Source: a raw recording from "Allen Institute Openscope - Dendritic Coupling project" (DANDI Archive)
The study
Awake head-fixed mice, free to run on a wheel, were habituated to Gabor-patch sequences and natural movies whose patterns were violated in later sessions. The collection was made to test predictive-coding proposals that differ on how coupling between apical dendrites and somata depends on the match between input and prediction.

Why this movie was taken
It samples a violation session in male mouse 634402 (Cux2-CreERT2;Camk2a-tTA;Ai93, 142 days), lateromedial visual area. Layer 2/3 pyramidal neurons express GCaMP6f (brighter when calcium rises). Two-photon planes recorded together: left, nominal 29 µm, aimed at apical dendrites (may include upper somata); right, 168 µm, aimed at cell bodies. Bright cells can ghost at the same spot in the other panel. Clip 0 to 50.17 s, 160 frames, each averaging 3 raw frames (9.5 Hz), so about 0.3 s per frame. Gabor sequences throughout ('rotate' block: four 0.3 s images, 0.3 s blank, every 1.5 s); surprise sequences 7.8 to 12.0 and 28.8 to 31.5 s. Running speed 0 throughout. Motion-corrected and denoised by the authors; contrast fixed separately per panel, gamma 0.7; scale not recorded; picture may be rotated or mirrored.

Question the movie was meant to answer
Which structures in each plane change brightness, when, and is there any relation between the planes or to regular and surprise sequences?

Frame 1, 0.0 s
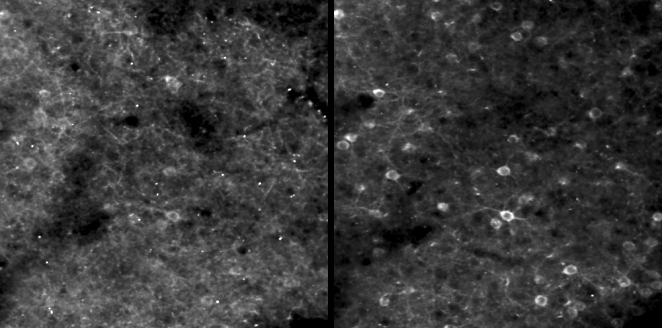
Layer 2/3 pyramidal neurons of a higher visual area are being sampled at two depths in a stationary, awake mouse. Each soma gathers mostly feedforward and local input near its base, while its apical tuft in layer 1 receives feedback from other areas. Spikes open voltage-gated calcium channels in the soma and can back-propagate into the tuft; local dendritic spikes and NMDA receptors can also admit calcium there. GCaMP6f reports all of these, rising quickly and decaying over several hundred milliseconds. The experiment asks whether unexpected images change how tuft and soma signals go together.

In the deeper plane, scattered somata appear as rings because the indicator is largely excluded from the nucleus, and a few show proximal dendrites. The superficial plane is a dense mesh of fine processes, with dark gaps that are probably blood vessels. Its bright puncta could be dendrites cut in cross-section or autofluorescent granules. The ring-shaped cell in the close-up lies exactly over the brightest deep soma, as do several fainter discs, so these are probably ghosts rather than upper-layer cells.

Regular sequences are running. One frame cannot separate activity from high expression or resting calcium, so the bright somata are only candidates for active cells.

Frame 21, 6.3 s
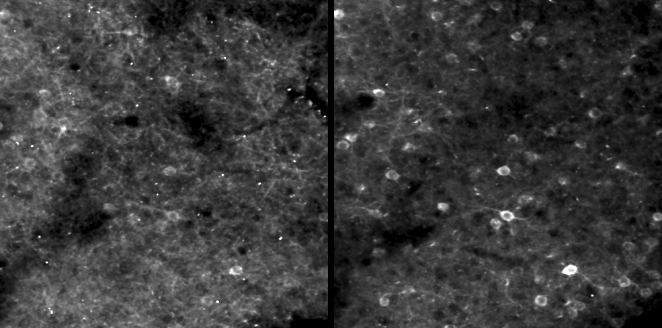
Layer 2/3 neurons fire sparsely but in quick succession, each flaring briefly while most neighbours stay at rest. A dim deep soma above and to the right of the brightest cell is bright by 1.3 s, higher at 2.2 s and nearly back to rest by 3.2 s, so it probably fired twice within a second. An upper-right soma follows at 2.5 s, one above the brightest cell at 4.7 s, one beside the left vessel-like gap at 5.0 s, the upper-left corner soma at 5.7 s, and a lower-right soma strongly at 6.3 s. Short spike bursts opening somatic calcium channels would explain these flares. The brightest soma barely changes, so high expression or resting calcium explains its brightness better than ongoing bursts.

The strongest flares reappear at matching superficial spots, as ghosts would. Two separate superficial signals are better dendritic candidates. Short processes at the upper right light at 4.4 to 4.7 s without a deep flare beneath. A punctum at the left lights at 3.2 to 3.5 s and again at 6.0 to 6.3 s, each time with a small deep profile a short way to its side. That displacement argues against a ghost, so this may be one dendrite cut at two depths.

Only regular sequences have run, so none of these events needs surprise.

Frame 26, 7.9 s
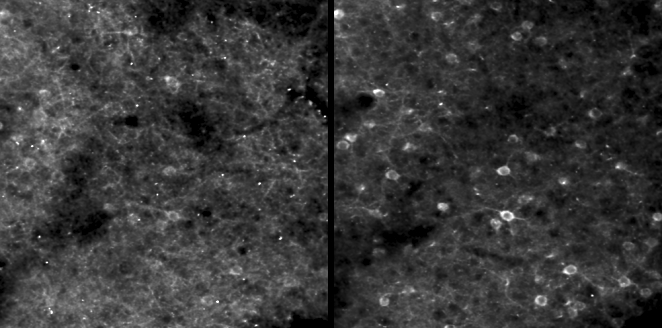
The neuron that flared at 6.3 s is clearing its calcium, with no sign of a second burst. Its soma dims steeply by 6.6 s and is close to its resting level by 6.9 to 7.3 s, while its nucleus shows as a dark centre again. Pumps and exchangers probably remove the calcium, but GCaMP6f's own unbinding also sets this pace. The matching superficial spot fades in step, supporting the ghost reading. The separate superficial punctum and its small deep partner both fall steeply by 6.6 s, so they fade as well as rise together.

A second cross-plane group now appears. Two superficial puncta toward the left edge brighten at 7.6 s and more at 7.9 s, together with a small deep profile lying to their right. None of them overlaps another, so a ghost cannot join them; calcium entering one dendrite, cut at two depths, would. The rise is already under way at 7.6 s, about when the first surprise sequences begin at 7.8 s.

The brightest soma and most neighbours stay steady. The soma above and to the right of it, active at 1.3 to 2.2 s, starts to brighten at 7.9 s. Neither onset can be called a surprise response, and no common change crosses either plane.

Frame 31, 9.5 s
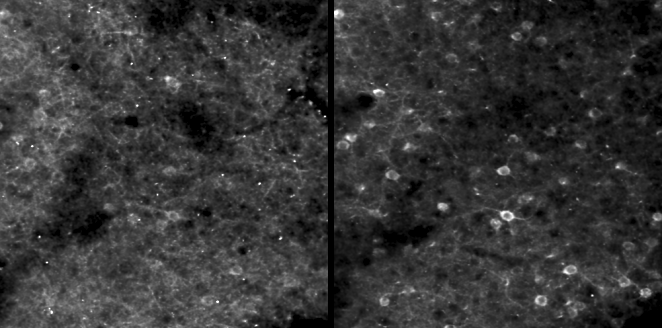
The deep neuron that began to brighten as the surprise sequences started has fired briefly and is clearing its calcium. Its soma peaks at 8.2 s and is near its resting level by 8.5 to 8.8 s, fitting a short spike burst. It also fired at 1.3 to 2.2 s, before any surprise, so this event does not show a surprise response.

Other deep structures take brief turns. A small profile at the right lights from 8.2 to 8.8 s, another below it peaks at 8.8 s, and a soma near the lower right edge brightens from 9.2 to 9.5 s, probably starting a burst of its own. The brightest soma stays steady.

In the superficial plane, the two puncta that lit at 7.6 to 7.9 s are fading at 8.2 s and close to rest by 8.5 s. The small deep profile to their right fades with them. Calcium clearing from a dendrite sampled at two depths fits better than noise or a focal shift, because the surrounding mesh does not change in step. The surprise sequences are still running, yet the wider dendritic mesh and most somata show no sustained common response.

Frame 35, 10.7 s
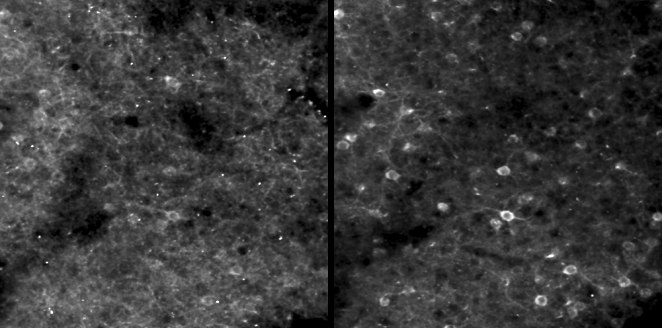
The neuron near the lower right edge of the deep plane has finished a brief event rather than beginning a sustained burst, as the last note suggested. Its soma is already much dimmer by 9.8 s and stays dim, so it probably fired only one or a few spikes, whose calcium cleared and left the indicator to unbind.

A different deep structure is now taking up calcium. A small, elongated profile above and to the left of the bright lower-right somata is faint at 10.1 to 10.4 s, then clearly bright at 10.7 s. It could be the edge of a soma or a stretch of dendrite, so spiking and local calcium entry both remain possible. Fine processes in the upper left also look slightly brighter, but only weakly.

The superficial mesh stays nearly steady, with no convincing partner for either deep event. Surprise sequences therefore still accompany scattered, unsynchronised activity, without a visible shared dendritic response.

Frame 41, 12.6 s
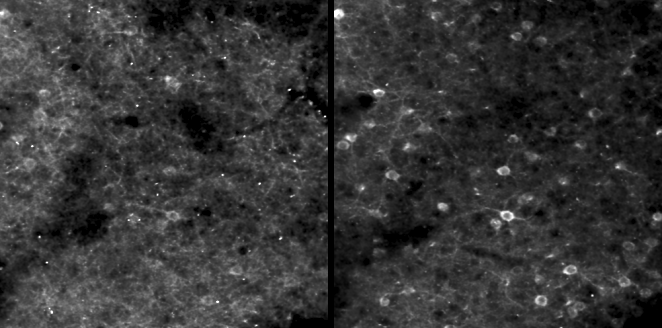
Sparse activity continues in the deep plane, then several neurons fire close together as the surprise sequences end at 12.0 s. The elongated profile that lit up at 10.7 s fades through 11.0 to 11.4 s and is near its resting level by 11.7 s, consistent with one brief calcium entry, though this does not settle whether it is soma or dendrite.

The soma above and to the right of the brightest cell flares at 11.0 to 11.4 s and has largely faded by 11.7 s. It is the cell that fired at 1.3 to 2.2 s and 8.2 s, so it fires both with and without surprise. At 12.0 s a small upper-left cell and the process rising from it brighten together, as expected when spikes carry calcium into soma and proximal dendrite. A right-edge soma rises with it and peaks at 12.3 s, when the upper-left corner soma also flares; both are falling by 12.6 s. The corner cell fired at 5.7 s too, so the return to regular sequences need not explain it.

The right-edge soma has a superficial ghost, but a separate superficial segment beside the ghost rises and falls with it. It could be that cell's dendrite, though one event cannot show this. The wider mesh shows no tuft event.

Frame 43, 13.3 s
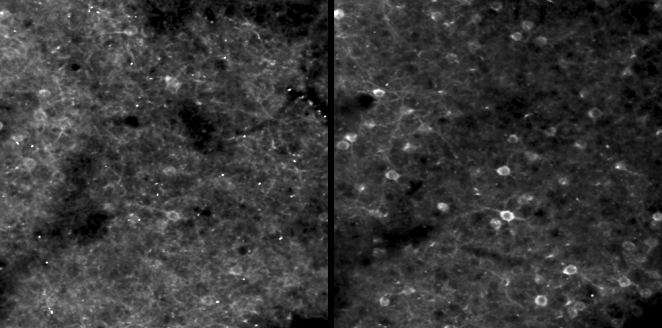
The superficial plane now shows its most convincing dendritic candidate so far. Several small spots between the central dark gaps, absent at 12.6 s, brighten together at 12.9 s and are dimmer but still visible at 13.3 s. Their shared onset and decay suggest calcium entering neighbouring parts of one dendrite, or branches of one tuft, followed by clearance and indicator unbinding. A back-propagating spike or a local dendritic or NMDA spike could cause this. A slight focal shift is less likely, because nearby processes keep their shape and brightness.

No deep soma flares at the matching positions, which argues against a ghost. The parent soma may lie elsewhere or outside the plane, so independence from somatic firing is not shown. In the deep plane, the upper-left corner soma and right-edge profile keep dimming, while a small process above centre seems slightly brighter at 13.3 s.

Regular sequences have resumed, and this single local event cannot be tied to them or to the earlier surprise.

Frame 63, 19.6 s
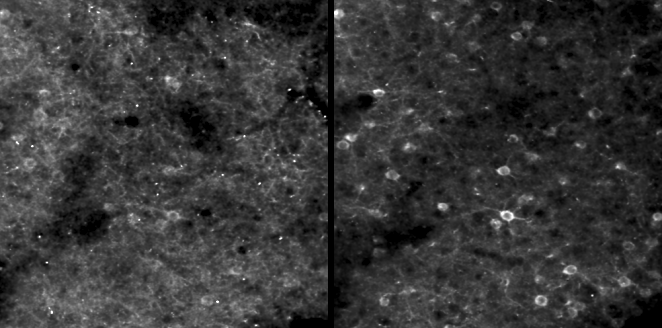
Regular sequences continue, and layer 2/3 activity stays sparse, but small structures at the two depths now light together. In the deep plane, the lower-right soma that flared at 6.3 s is bright again at 13.9 to 14.2 s and back to rest by 14.5 s. The soma beside the dark vessel-like gap at upper left peaks at 14.5 s and falls by 14.8 s. Both fit short spike bursts followed by calcium clearance.

A superficial spot at the right and a small deep profile displaced from it rise at 16.7 s, peak at 17.0 s and fade by 17.7 s. At 17.7 s a narrow, slanted deep profile lights, together with two superficial puncta well to its left, and all are near rest by 18.3 s. The slanted profile is far narrower than a soma, so it is probably an apical dendrite cut obliquely. Because the partners do not overlap, ghosts are a poor explanation; a dendrite rising at a slant could join them, carrying either a back-propagated or a dendritic spike.

The spots that lit at 12.9 s are at rest by 13.6 s. Another superficial spot at the upper right flares alone at 19.2 s. The mesh shows no shared rise that would indicate broad tuft recruitment.

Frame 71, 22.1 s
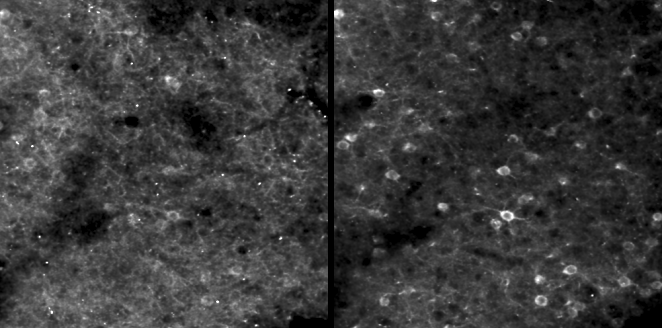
Layer 2/3 firing stays sparse during the regular sequences, while one dendritic group repeats. The soma in the upper left corner of the deep plane, active at 5.7 and 12.3 s, flares at 21.1 to 21.5 s and is dimmer by 21.8 s, probably after another short spike burst. No surprise came near this flare or the first, so the cell does not need one to fire. Its matching corner in the superficial plane brightens too, as expected of a ghost. At 22.1 s a soma just above the bright lower-right cell flares, as do profiles at the top and right edges. They could share input, but one coincidence cannot show it.

The two superficial puncta near the left edge that lit at 7.6 to 7.9 s light again at 21.1 to 21.5 s, and the small deep profile to their right joins them again. This repeat strengthens the idea of one dendrite sampled at two depths, and shows that surprise is not required.

A forked superficial process at the right, lit at 19.6 s, is dim by 19.9 to 20.5 s and brightens again at 22.1 s. Brief calcium in a small dendritic stretch would fit. The wider mesh shows no broad tuft recruitment.

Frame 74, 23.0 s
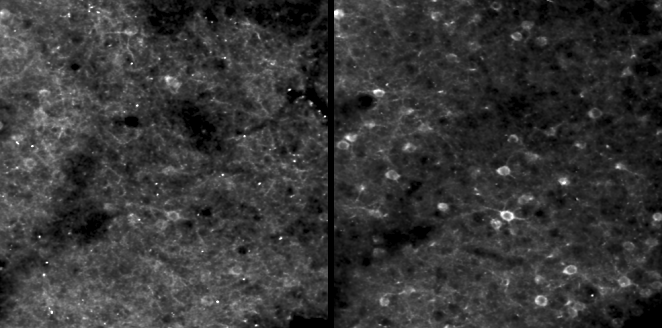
Layer 2/3 activity passes from one neuron to another while regular sequences continue. In the deep plane, the soma just above the bright lower-right cell peaks at 22.4 s and has lost most of its rise by 22.7 s, so it probably fired a short burst and then cleared its calcium. The right-edge soma that brightened alongside it stays up through 22.7 s and is dim by 23.0 s, but that single coincidence cannot show shared input. The bright cell directly below keeps its level, so the flare did not spread to this neighbour.

The soma above and to the right of the brightest dendrite-bearing cell is at rest through 22.7 s and flares at 23.0 s, probably as its own burst begins. It is the cell that fired at 1.3 to 2.2, 8.2 and 11.0 s, so it fires repeatedly under both kinds of sequence. The two superficial puncta nearest its ghost do not brighten with it.

The forked superficial process at the right peaks at 22.4 s and fades by 23.0 s, fitting brief dendritic calcium. It also lit at 19.6 s without the soma that flared at 22.4 s, so it is not reliably tied to that cell. A tiny spot toward the lower left at 23.0 s could be dendritic calcium or noise.

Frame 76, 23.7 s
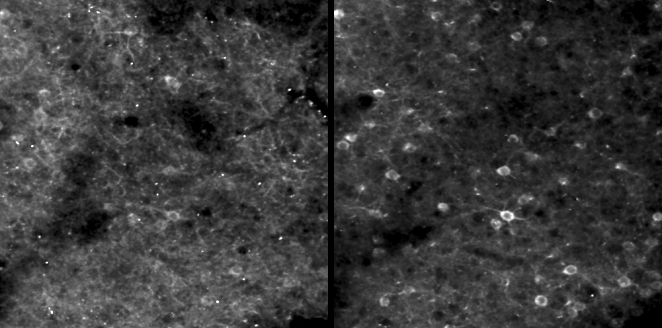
The neuron above and to the right of the brightest dendrite-bearing cell has finished its event without visibly extending it. Its soma is bright at 23.0 s, keeps about three quarters of its rise at 23.3 s and is near its resting level at 23.7 s. A short group of spikes, followed by calcium extrusion and GCaMP6f unbinding, would explain this fall, so a prolonged burst now looks less likely. The neighbouring somata hold steady and no other deep cell clearly flares, leaving the sampled population briefly quiet during regular sequences.

In the superficial plane, the tiny spot toward the lower left is gone by 23.3 to 23.7 s, which fits brief dendritic calcium. The forked process at the right brightens again at 23.7 s, its two stretches rising together as they did at 19.6 and 22.4 s, so they are probably one dendrite with repeated calcium entry rather than flicker. The two puncta near the left edge that lit at 7.9 and 21.5 s also brighten weakly, this time with little change in their deep partner. Most bright puncta never change, as expected of autofluorescent granules or persistently bright processes. No tuft event is clearly tied to the somatic decay.

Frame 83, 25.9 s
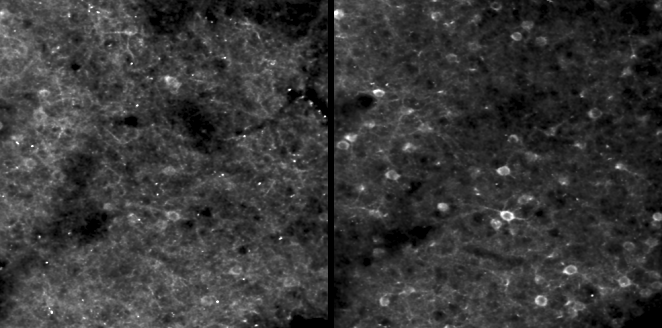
Activity in layer 2/3 moves to the upper right of the deep plane, where two close-set structures take up calcium in turn during regular sequences. A small soma there, active earlier at 2.5 s, brightens at 24.3 s. By 24.6 s it is fading, and a compact profile just above it flares strongly along with a thin process rising from it. Both are near rest by 25.2 s, which fits brief spiking followed by calcium clearance. A back-propagating spike crosses such a distance in milliseconds, so the lag of about 0.3 s points to two neighbouring cells, or to separate events, more than to one spike spreading. A tiny profile to their lower left brightens at 25.2 to 25.6 s and is weaker by 25.9 s. A soma beside the left vessel-like gap also brightens at 24.3 to 24.6 s.

At 24.6 s the narrow, slanted deep profile that lit at 17.7 s brightens weakly, and one of its displaced superficial puncta brightens weakly with it. This supports their earlier pairing only modestly, because both changes are small. The surrounding mesh stays steady, with no convincing tuft partner for the two upper-right flares.

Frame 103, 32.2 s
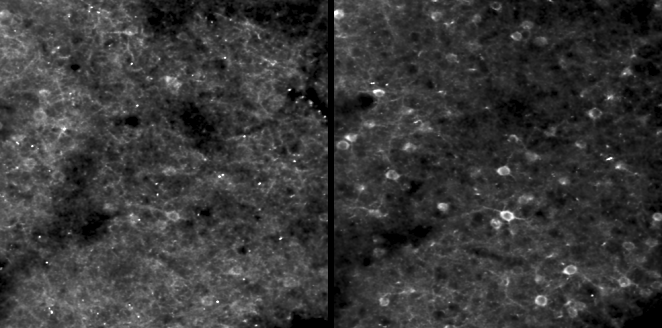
Several layer 2/3 structures fire during the second surprise block (28.8 to 31.5 s), one of them strongly. The lower-right deep soma flares at 29.7 s, its third event. At 30.6 to 30.9 s a small upper-right soma produces one of the largest flares so far, falls to about half by 31.2 s, then rises again at 31.9 s, suggesting repeated bursts. A top-edge cell flares at 30.6 s too. All three also fired outside surprise, the upper-right soma at 2.5 and 24.3 s.

The upper-right soma's superficial match brightens as a ghost would, but separate processes around it light as well. An oblique one rises slowly from about 28.4 s, before the block, peaks at 30.6 to 30.9 s and is nearly at rest by 32.2 s. A short one below flares at 29.0 to 29.3 s without the soma, then again with it. These may be dendrites of that cell or neighbours sharing input.

From 31.6 to 32.2 s, around the return to regular sequences, two familiar cross-plane groups relight: the left punctum with its deep partner, and the slanted deep profile with its two displaced puncta. A superficial vessel-like gap fills in slightly but lastingly, so depth drift alone does not explain these brief signals. A short left process had flared at 28.1 s, before surprise.

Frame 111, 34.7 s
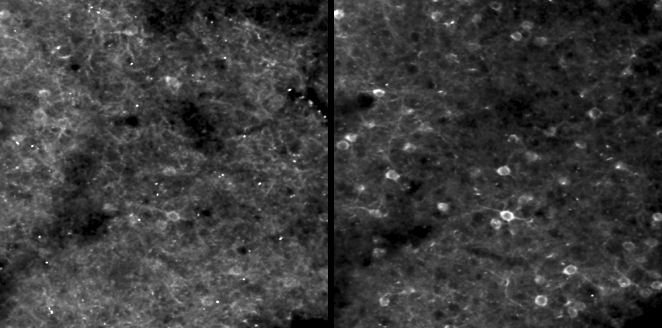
Calcium rises together in a deep dendrite-like profile and its displaced superficial partners, and a nearby soma fires just after. The slanted deep profile at the right dims after 32.2 s, relights abruptly at 33.4 s and falls by 34.1 s. The two superficial puncta well to its left follow the same course, as they did at 17.7 and 32.2 s. The soma above and to the right of the brightest cell is at rest at 33.1 s, partly lit at 33.4 s, peaks only at 33.8 s and has largely faded by 34.4 s. One punctum lies beside this soma's ghost, but it leads the soma here and lit without it at 17.7 and 32.2 s, while the soma fired at 2.2, 11.0 and 23.0 s without it. The puncta therefore belong with the slanted profile, probably one obliquely rising apical dendrite whose own soma is not identified. A back-propagating or a dendritic spike could fill it. Input shared with the nearby soma is possible.

Other neurons also fire. A soma above and to the right of centre is bright at 32.5 to 32.8 s. At the left, a soma and its process rise from 33.1 s, peak at 33.4 s and dim by 33.8 s, consistent with calcium in soma and proximal dendrite. At 34.7 s a lower-right edge soma brightens. The wider mesh shows no shared response.

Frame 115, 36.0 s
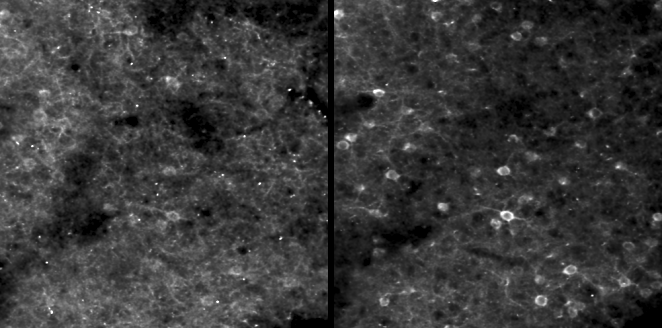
Calcium enters neighbouring stretches of dendrite in the upper left of the superficial plane, giving a strong local tuft candidate during regular sequences. A short process, a spot above it and a Y-shaped branch beside it are already lit at 34.7 s, brighten together at 35.0 s, dim by 35.3 s and are almost gone by 35.7 s. The shared rise and fall suggest branches of one tuft, although cells sharing input would look similar. Nearby puncta and mesh stay steady, which makes a depth shift less likely.

No deep structure flares at the matching place, but a small deep profile displaced above and to the right rises at 34.7 s, peaks at 35.0 s and fades by 35.7 s in step with the branches. Its displacement is in the same general direction as the earlier cross-plane pairs, as slanted apical dendrites would give. It could be the stem of this tuft, filled by a back-propagating or a dendritic spike, but one event cannot establish the link.

Elsewhere in the deep plane, the lower-right edge soma clears its calcium by 36.0 s. The soma that flared at 33.8 s brightens again, more weakly, at 35.0 to 35.3 s, and a profile cut by the top edge lights from 35.7 s. The wider tuft mesh shows no shared response.

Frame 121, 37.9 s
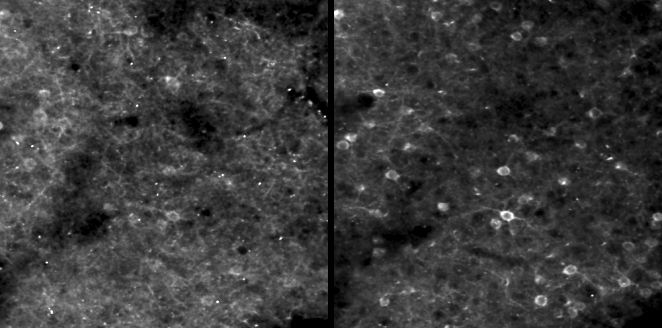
Layer 2/3 neurons are again taking brief turns, and a repeat firer appears. The deep soma just above the bright lower-right cell brightens slightly at 36.9 s, flares at 37.2 s, is still fading at 37.5 s and has lost most of its rise by 37.9 s, fitting a short spike burst followed by clearance. It is the cell that flared at 22.1 to 22.4 s; neither event fell in a surprise block. The bright cell below holds steady, while the profile at the top edge has faded by 37.9 s.

At 37.9 s the soma above and to the right of the brightest cell lights up, together with the slanted deep profile farther to its upper right, much as at 33.4 to 33.8 s. This second coincidence makes shared input more plausible. The two superficial puncta that accompany the slanted profile begin to brighten with it, so its link to the superficial plane repeats. The superficial spot over the soma brightens too, fitting a ghost.

Elsewhere in the superficial plane, a left-edge spot and a fine oblique process at the lower left are clearer at 37.9 s. These may be dendritic calcium; the wider mesh does not light as a whole.

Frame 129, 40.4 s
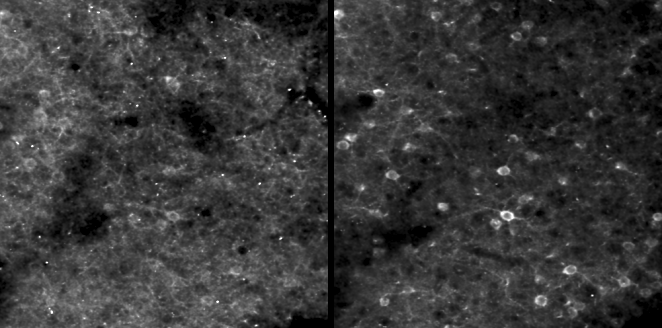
Paired deep and superficial dendritic signals complete another event, followed by quiet during regular sequences. The slanted deep profile and its two displaced superficial puncta peak together at 38.2 s and are near rest by 38.8 s. This is now a repeated pairing across depths, as expected of calcium filling an apical dendrite and its upper branches. The soma above and to the right of the brightest cell also peaks at 38.2 s, but decays more slowly, nearing rest by 39.4 s. It is the cell that flared at 33.8 s. It has fired many times without these puncta, so its agreement here points to shared input rather than to its own tuft. The punctum beside its ghost that stays bright throughout is probably an autofluorescent granule and carries no information about calcium.

The fine oblique process at the lower left of the superficial plane lights along its length at 38.2 s and fades by 38.8 s while the surrounding tissue does not change in step, so dendritic calcium explains it better than focal shift. The forked process at the right, lit earlier at 19.6, 22.4 and 23.7 s, flares strongly at 38.8 to 39.1 s, and another oblique one at the upper right at 39.1 s, without obvious deep partners. No broad tuft event follows.

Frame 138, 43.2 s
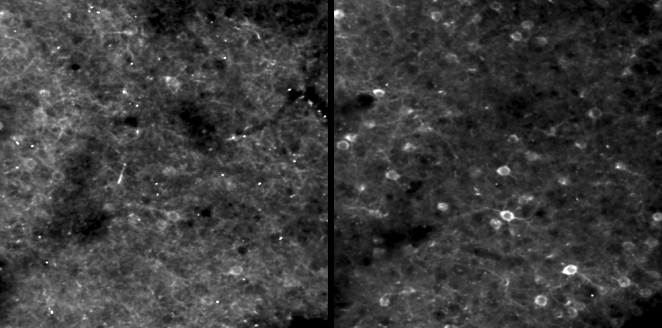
Calcium surges into several superficial dendrites at once, in the most widespread superficial event of the clip so far, during regular sequences. An oblique process between the dark gaps on the left stays faint through 42.9 s, then flares along its length at 43.2 s. Two small spots above it, a short process beside the vessel-like gap to its right and segments near the left edge light in the same frame. The mesh as a whole also brightens slightly, by about 6%, which suggests wider input or arousal on top of the local flares. No deep somata flare at the main segments' matching positions, and the steady brightest soma makes a focal shift unlikely. One tuft could supply neighbouring branches, but the spread favours several dendrites sharing input.

In the deep plane, a lower-right soma brightens at 42.9 s and more at 43.2 s, suggesting a growing spike burst. It is the cell that flared at 6.3, 14.2 and 29.7 s. None of those flares lit these dendrites, so simple back-propagation from it is a poor explanation. Its ghost brightens too.

The preceding seconds were not silent: a left-edge soma flared at 41.6 s and faded by 42.3 s, and the soma above and to the right of the brightest cell flared at 42.6 s.

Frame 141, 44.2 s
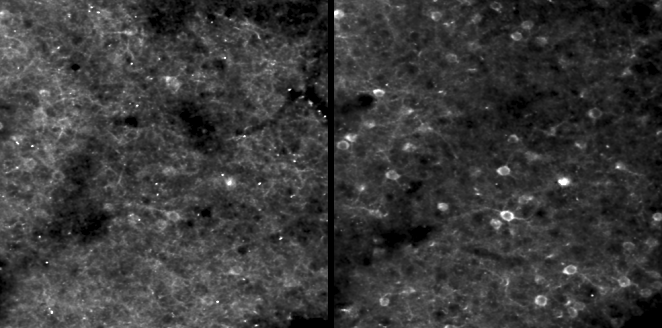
The dendritic and somatic events of 43.2 s have now both ended, and other layer 2/3 neurons start firing during regular sequences. In the superficial plane, the oblique process weakens from 43.5 s and is much fainter by 43.9 s, and the spots above it and the short process beside the vessel-like gap fade over the same period. The mesh as a whole also returns toward its earlier level. This shared decay supports one synchronous calcium event, in branches of one tuft or in dendrites sharing input. The lower-right soma drops steeply by 43.5 s and is near rest by 43.9 s, so its burst was not growing further.

At 44.2 s the soma above and to the right of the brightest cell flares from rest within one frame, its largest event, probably a spike burst. It fired at 42.6, 38.2 and 33.8 s too, so it fires repeatedly without a nearby surprise. Its superficial match brightens as a ghost would. The two puncta that lit with the slanted deep profile stay dark, as does that profile, which shows they are not tied to this soma. The bright punctum beside the ghost is the unchanging granule. A small soma in the lower left corner flares in the same frame; one coincidence cannot show shared input.

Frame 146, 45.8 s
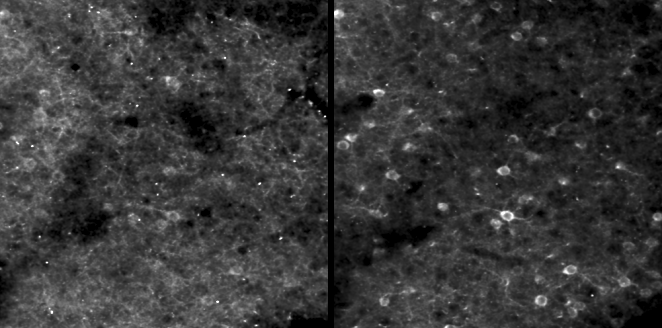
The layer 2/3 neuron that fired at 44.2 s clears its calcium without a visible second burst, while activity passes to cells at the edges of the deep plane during regular sequences. Its soma is already weaker by 44.5 s, keeps roughly a quarter of its rise at 44.8 s and declines slowly through 45.8 s. This steep early fall followed by a slower tail fits one short spike burst, with calcium extrusion and GCaMP6f unbinding together setting the pace. The lower-left corner soma that flared in the same frame fades faster and is dim by 44.8 s.

The superficial spot over the active soma fades in step, as a ghost would. The punctum just beside it never changes, so it is probably an autofluorescent granule and says nothing about coupling.

A soma at the lower-right edge of the deep plane is brighter at 44.5 to 44.8 s and then dims. A cell cut by the bottom edge flares at 45.1 to 45.4 s and is mostly dim again by 45.8 s, so firing has not stopped. The brightest soma and its dendrites hold steady, and the superficial mesh shows no shared calcium rise.

